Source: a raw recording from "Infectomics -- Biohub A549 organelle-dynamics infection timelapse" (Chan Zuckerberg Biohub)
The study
Live A549 human lung adenocarcinoma cells carrying fluorescent reporters were imaged in 3D over time on Mantis, a label-free and light-sheet fluorescence microscope, in three conditions: uninfected (well B2), dengue virus at MOI 5 (B3) and Zika virus at MOI 5 (B4), 81 fields each.

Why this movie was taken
It is one field of the dengue well, part of a systematic collection on organelle dynamics during infection; nobody chose it for what it shows. Left panel: fluorescence, green = CAAX-mScarlet (plasma membrane), magenta = H2B-IFP (nucleus). Right panel: label-free phase of the same field, one plane. 11 frames, 120 min apart, from 5 h to 25 h after infection, taking the archive's 'hours post perturbation' as the first frame; 0.260 µm per pixel. No channel reports which cells are infected. Fluorescence is a projection that may not span the cells' whole depth, reduced in size, shown at gamma 0.7 with fixed contrast; the brightest parts can saturate. Bleaching, drift and focus were not corrected. Fields of one well can overlap, so they are not independent replicates.

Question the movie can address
What, if anything, happens to the cells' shape, membrane, nuclei, number and phase texture over these 20 h in the dengue well, and does it differ from uninfected fields?

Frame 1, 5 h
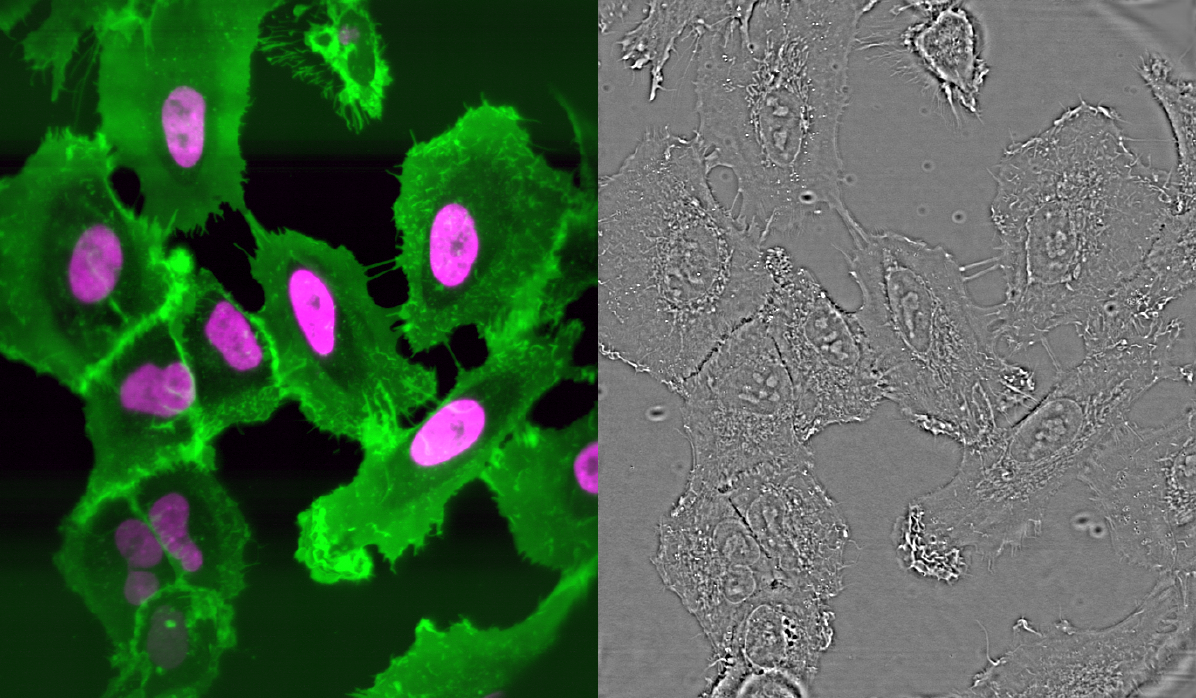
These are A549 lung epithelial cells in a sparse, flat layer. CAAX-mScarlet, held in the membrane by its lipid-modified tail, outlines the cell surface. H2B-IFP, built into nucleosomes, reports chromatin. Phase adds refractive detail: nucleoli inside the nuclei and cytoplasmic granules that probably include mitochondria and lipid droplets. Dengue is known to enter by endocytosis and copy its RNA on remodelled ER membranes outside the nucleus, so neither reporter reads replication directly. The experiment can probe only downstream effects on shape, adhesion, chromatin, division and survival.

At 5 h, infection in other work is usually in its entry and early translation stages, and most cells here look well attached. They are broadly spread, with smooth oval nuclei and clear nucleoli. Neighbours share membrane-rich borders, and thin processes bridge some gaps. One elongated cell piles its membrane into folds at one end, rough in phase too, probably a ruffling front, though a retracting end is possible.

Two exceptions matter as a baseline. A small, contracted cell at the upper edge trails many fibres and has weak H2B signal, suggesting retraction or poor health. In the lower left cluster, several nuclei are lobed or split, probably from earlier faulty divisions. Neither can be assigned to dengue.

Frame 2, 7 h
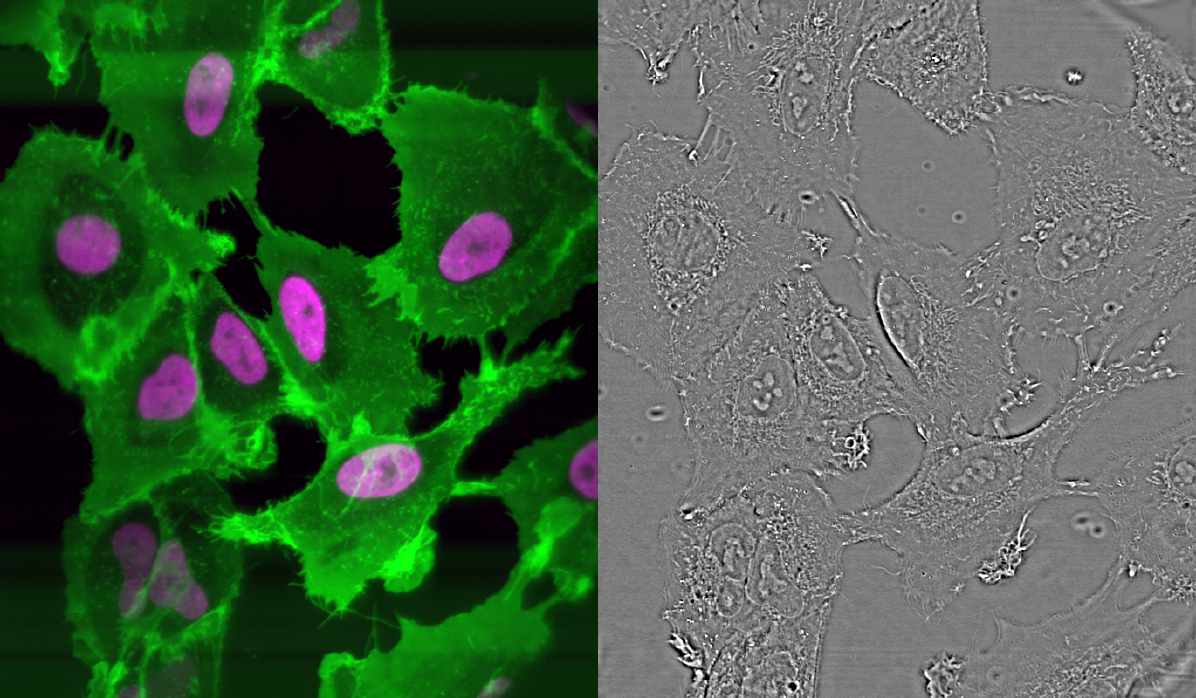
The cells are migrating and spreading, which takes a working actin cytoskeleton and turnover of adhesions. The elongated cell settles the earlier doubt about its folded end: its nucleus and body have advanced that way while the opposite side has narrowed into a tail, so the folds were a ruffling front. It now ruffles at its lower edge and reaches toward the lower left cluster, where a neighbour has raised its own ruffle. Such ruffles are probably driven by Rac and branched actin.

The upper right cell has widened and its nucleus has turned, closing the gap to the central cell that thin processes had bridged.

The contracted upper cell appears to have re-spread, its weak H2B signal suggesting the same cell, so my reading of poor health now looks doubtful. One formerly lobed nucleus is now smoothly oval, so that shape was not fixed; those below remain lobed.

The large left cell's oval nucleus has become nearly circular, with even H2B and no distinct nucleoli in phase. That could be an approach to mitosis, since nucleoli disperse in prophase, but the chromatin is not yet visibly condensed. I see no overt mitosis or death. H2B has dimmed in nearly every nucleus together, which suggests bleaching or illumination, and nothing here points specifically to dengue.

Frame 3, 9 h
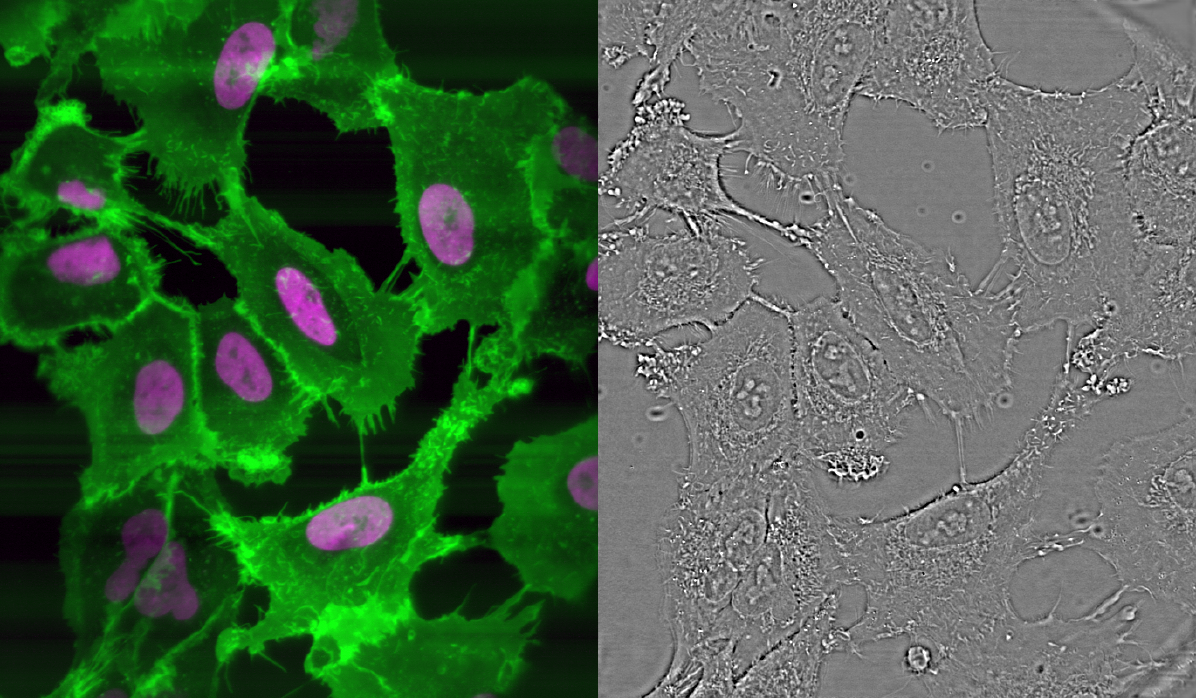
One cell has most likely divided. The large left cell, with its single round nucleus at 7 h, is replaced by two smaller cells with small, uneven nuclei and a membrane-rich border between them. Rounding and cleavage fell between frames, so a neighbour entering from outside the field remains possible. Still, the pair covers less ground than the earlier cell, and long fibres span the gap toward the central cell, as expected if a mitotic cell contracts, keeps some adhesions and then respreads. If so, at least one cell in this dengue well could still cycle, though nothing shows it was infected.

Elsewhere, contacts are being remade. The central cell has drawn apart from the elongated cell, leaving one thin membrane tether, probably a stretched remnant of their contact. The elongated cell has pushed its ruffling front onto the cell below, while its tail stays attached and carries many surface folds. The lobed nuclei persist, and I see no clear death.

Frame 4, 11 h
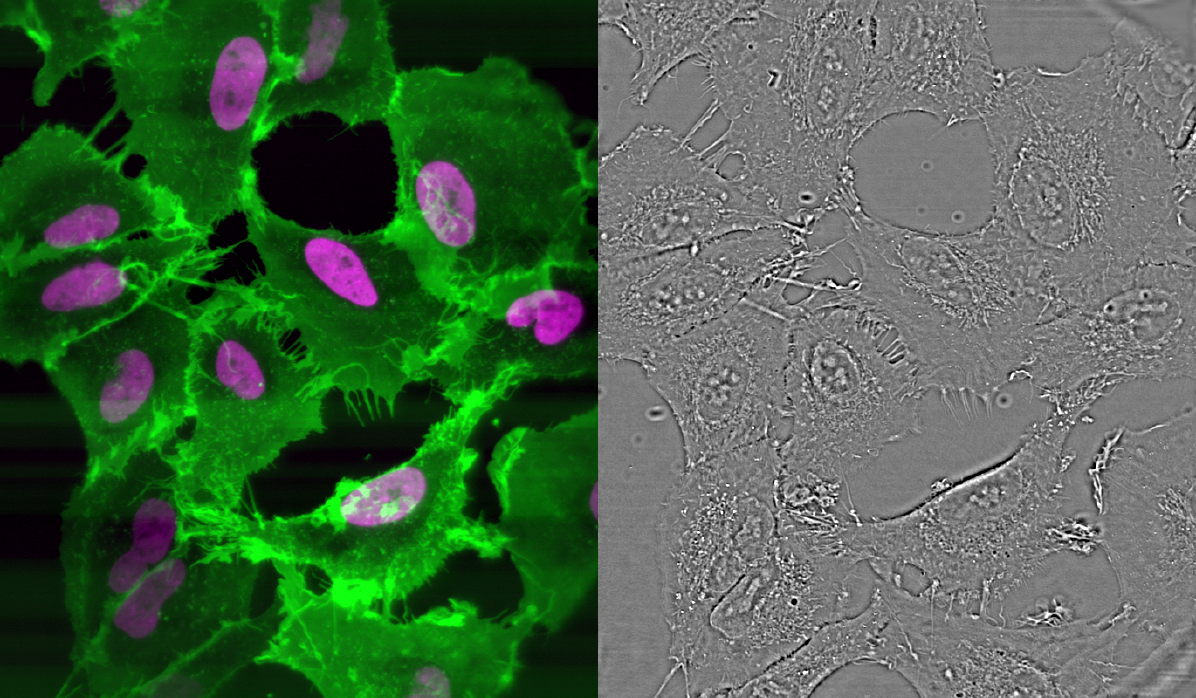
The pair at the left now looks more convincingly like daughters of a division: both cells have respread, and their once small, uneven nuclei are larger, similar ovals with nucleoli visible in phase. That is what exit from mitosis should look like as chromatin decondenses and nucleoli reform, although cleavage itself was never caught.

The layer is also knitting together. The central cell has broadened and shifted toward its upper right neighbour, turning their few bridging processes into a wide overlapping contact and enclosing a rounded gap. Its smooth, concave rim suggests edges under actomyosin tension. The thin tether to the elongated cell is gone, leaving short fibres along the central cell's lower edge, probably retraction fibres.

Its lower left neighbour has replaced a compact ruffle with a broad, flat lamella, while the elongated cell has gathered membrane folds over its nucleus. A cell with a deeply indented nucleus has moved in from the right. I see no death; these remain ordinary motile behaviours that do not identify infection.

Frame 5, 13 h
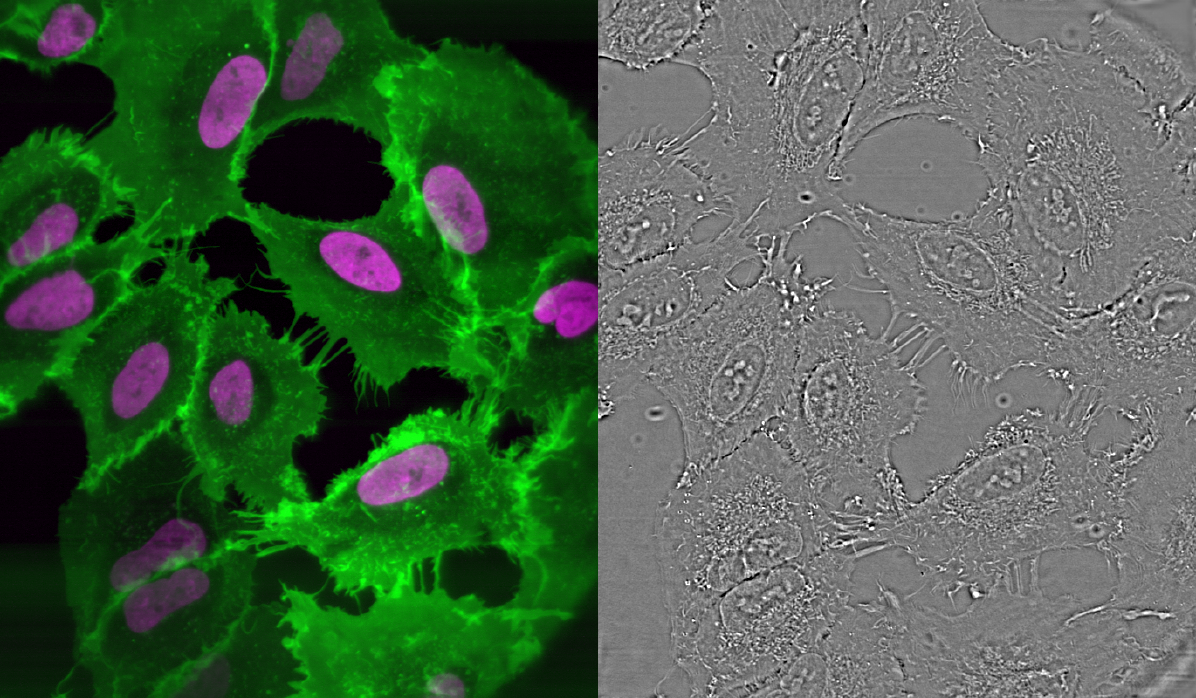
The elongated cell is changing its polarity. The edge facing the open gap, smooth and concave at 11 h, now bulges outward with dense ruffles, and its long upper right tail has shortened into a broader, fibre-rich contact. The folds over its nucleus have largely cleared. Probably Rac-driven protrusion has switched to the free edge as contractility there relaxed. Along its lower side, strands span widened gaps to the cell below, so that contact is partly peeling away. The right-hand neighbour has meanwhile spread up against it.

The lower left neighbour has withdrawn its flat lamella to a serrated edge, and taut fibres link it to the central cell, suggesting partial retraction with adhesions still holding. The daughter pair has shifted away from the central cell, and the upper daughter now has a ruffled outer margin.

The nuclei in the lower left cluster look smoother, so their lobing was at least partly reversible or due to overlap, weakening my faulty-division reading. I see no new mitosis, death or distinct phase-texture change.

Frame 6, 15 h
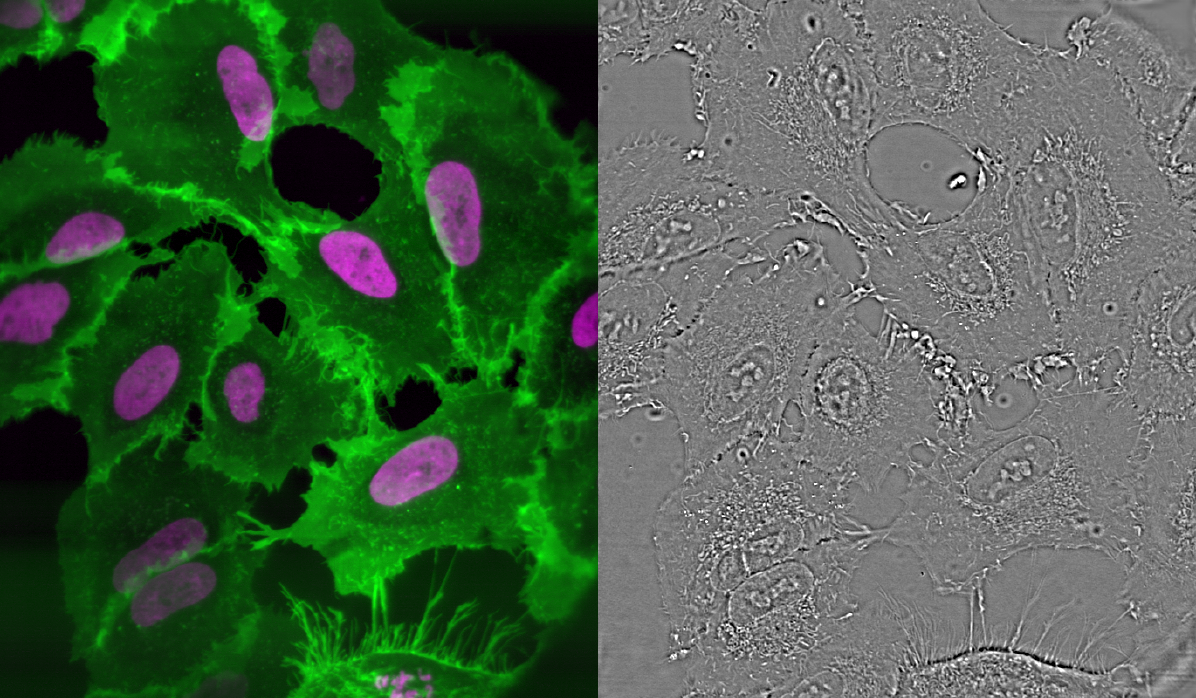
The cell at the lower edge has probably entered mitosis. At 13 h it was a flat sheet; now its body has drawn in to a thick, smoothly arched edge in phase, leaving a fan of retraction fibres, while its H2B has changed from a diffuse patch into separate clumps. Mitotic A549 cells are expected to round by losing adhesions and raising cortical tension as chromosomes condense. Apoptosis could also fragment chromatin, but I see no blebbing; the next frame should help decide. Division would show that this cell can still cycle, not whether it is infected.

Above it, the elongated cell has used its ruffling edge to advance. Its dense folds have flattened into a broad lamella filling most of the open gap. The lower left neighbour has reversed its withdrawal, and its taut fibres to the central cell have become a ruffled, overlapping contact. The rounded gap above has also shrunk. Such spreading and gap closure are ordinary epithelial behaviours and show no dengue-specific damage.

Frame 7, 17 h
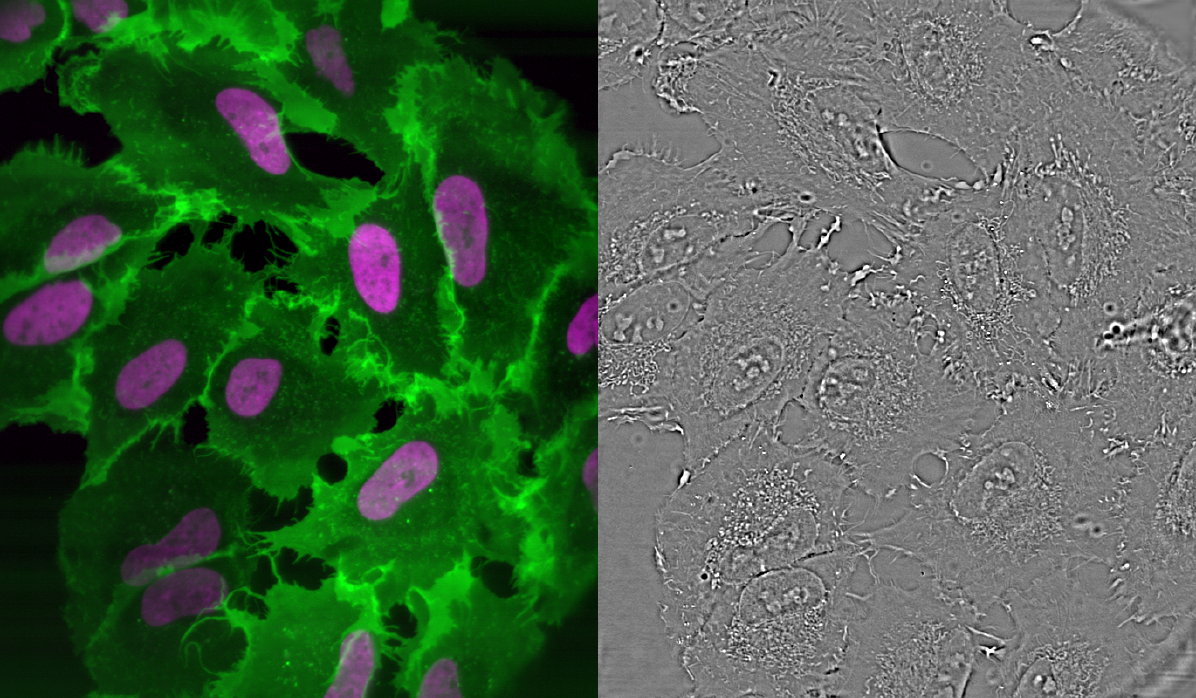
The lower-edge cell has most likely completed division, supporting mitosis over apoptosis. Its clumped chromatin and thick arched body have given way to two smooth interphase nuclei, with nucleoli in phase, while flat, membrane-rich sheets have advanced over the former retraction fibres. Daughters are expected to respread this way as cortical tension falls and adhesions rebuild, though cleavage fell between frames. This second probable division suggests that cycling continues in the dengue well; neither cell's infection status is known.

The new sheets now meet the elongated cell, leaving only small gaps. Above, the rounded gap has narrowed to a lens and the central cell's nucleus has turned upright, probably as surrounding cells spread and pull on it. Closure is not uniform: the left contact has opened into gaps crossed by fine strands.

The upper cell of the lower left cluster carries conspicuous cytoplasmic granules beside its nucleus, possibly mitochondria, vesicles or lipid droplets. They were already there at 15 h and their texture has not clearly changed since, so I would not read them as a new effect of infection. A refractile mass at the right-hand cell has no matching chromatin fragmentation, so I would not call it death.

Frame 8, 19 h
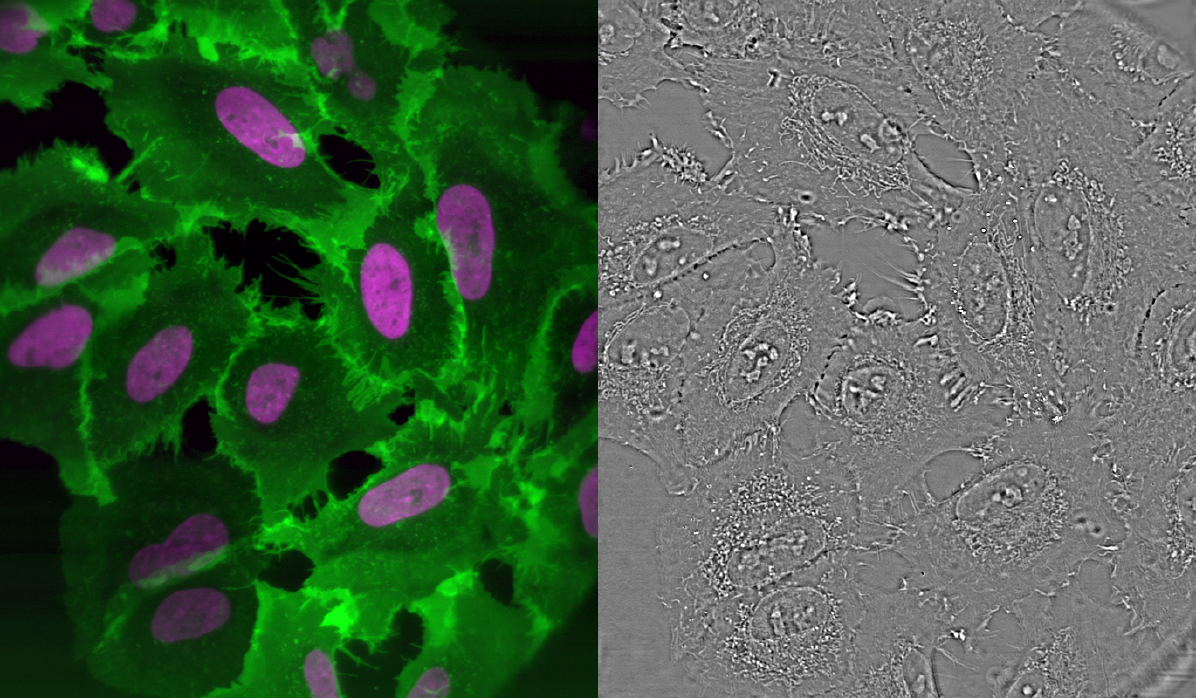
The central cell has drawn back from its left and lower left neighbours, so the contact that was coming apart at 17 h has now opened. Several small gaps have merged into one larger gap, and long fibres extend into it from the central cell's edge. These are probably retraction fibres, left where adhesions held while contractility pulled the edge back. Retraction is local: the cell at the far left has spread into open ground and now shares a long, membrane-rich border with its neighbour.

The weak-H2B upper nucleus, a single tapered body at 17 h, is now lobed, with a smaller part at one end joined to it by a faint neck of H2B signal. This favours a constricted or budding nucleus over a detached micronucleus, although overlap in projection could contribute; phase shows no shrunken, refractile corpse, so death is unproven.

The right-hand cell's refractile mass has gone and an oval nuclear outline is visible, supporting my decision not to call death. The granules in the lower left cluster look much as they did two hours ago. Neither cell identifies dengue.

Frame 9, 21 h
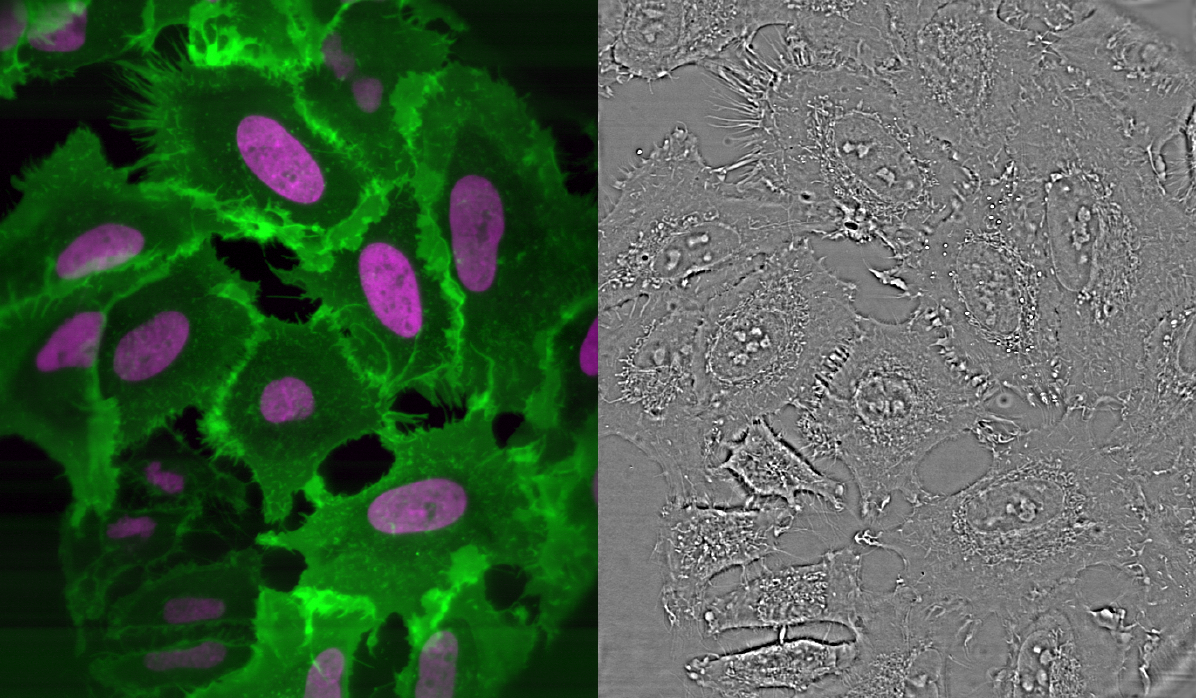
Two neighbouring cells in the lower left cluster have most likely divided within the same two hours. Their two large interphase nuclei have become four small ones, arranged as two pairs, each in its own contracted, sharp-edged body. The lower pair lies parallel across a cleft, and phase shows a short strand joining the cells, probably an intercellular bridge awaiting abscission. The upper pair's more compact, uneven chromatin suggests it is slightly behind. Near-synchrony would fit sister cells. Pairing and separate bodies argue against apoptotic shrinkage, though metaphase and cleavage fell between frames. Cytoplasmic granules lie inside the daughters, so they did not prevent division; infection status remains unknown.

The large upper cell has pulled away from the open ground on its left, leaving a fan of retraction fibres, while its opposite side has closed the lens-shaped gap, consistent with migration in that direction. The gap beside the central cell has narrowed again. The weak-H2B nucleus is still two parts joined by a faint neck, with no further pieces, which weakens early apoptosis.

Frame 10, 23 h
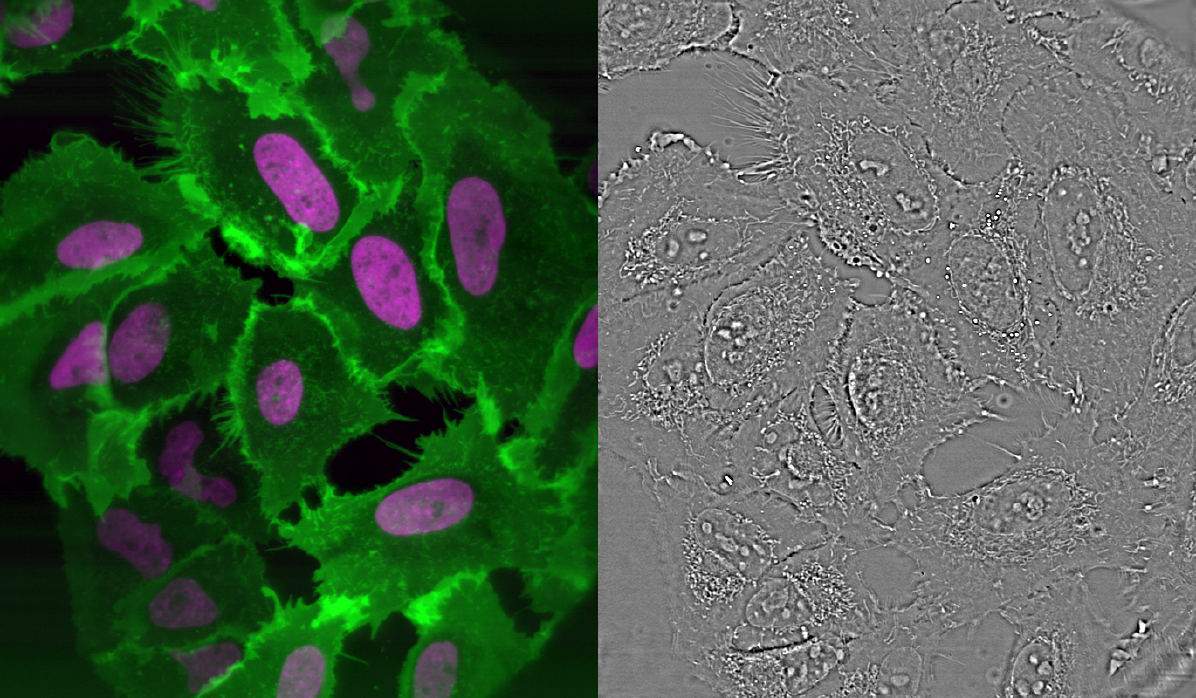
The four daughters in the lower left cluster have left mitosis and respread, which supports two completed divisions. Their small nuclei have enlarged, nucleoli are visible again in phase, and the sharp-edged bodies have flattened to refill the gaps around them. The lower pair is still joined: a short refractile strand crosses the narrowed cleft between them, so their bridge has probably outlasted nuclear reassembly and abscission is not yet complete. The uppermost daughter's nucleus is dumbbell-shaped, possibly from uneven reassembly of the envelope around chromatin. The early lobed nuclei here may therefore have been recently divided cells that later smoothed out.

The weak-H2B upper nucleus now shows its two parts joined by a clearer neck, favouring a lobed nucleus over a detached micronucleus or apoptotic fragmentation.

The central cell's lower left neighbour has narrowed and its nucleus has lengthened, while its contact with the elongated cell has peeled away, merging two gaps into one. Above, the large cell has piled dense membrane folds along its lower edge as the gap beside the central cell shrinks. I see no clear death or dengue-specific change.

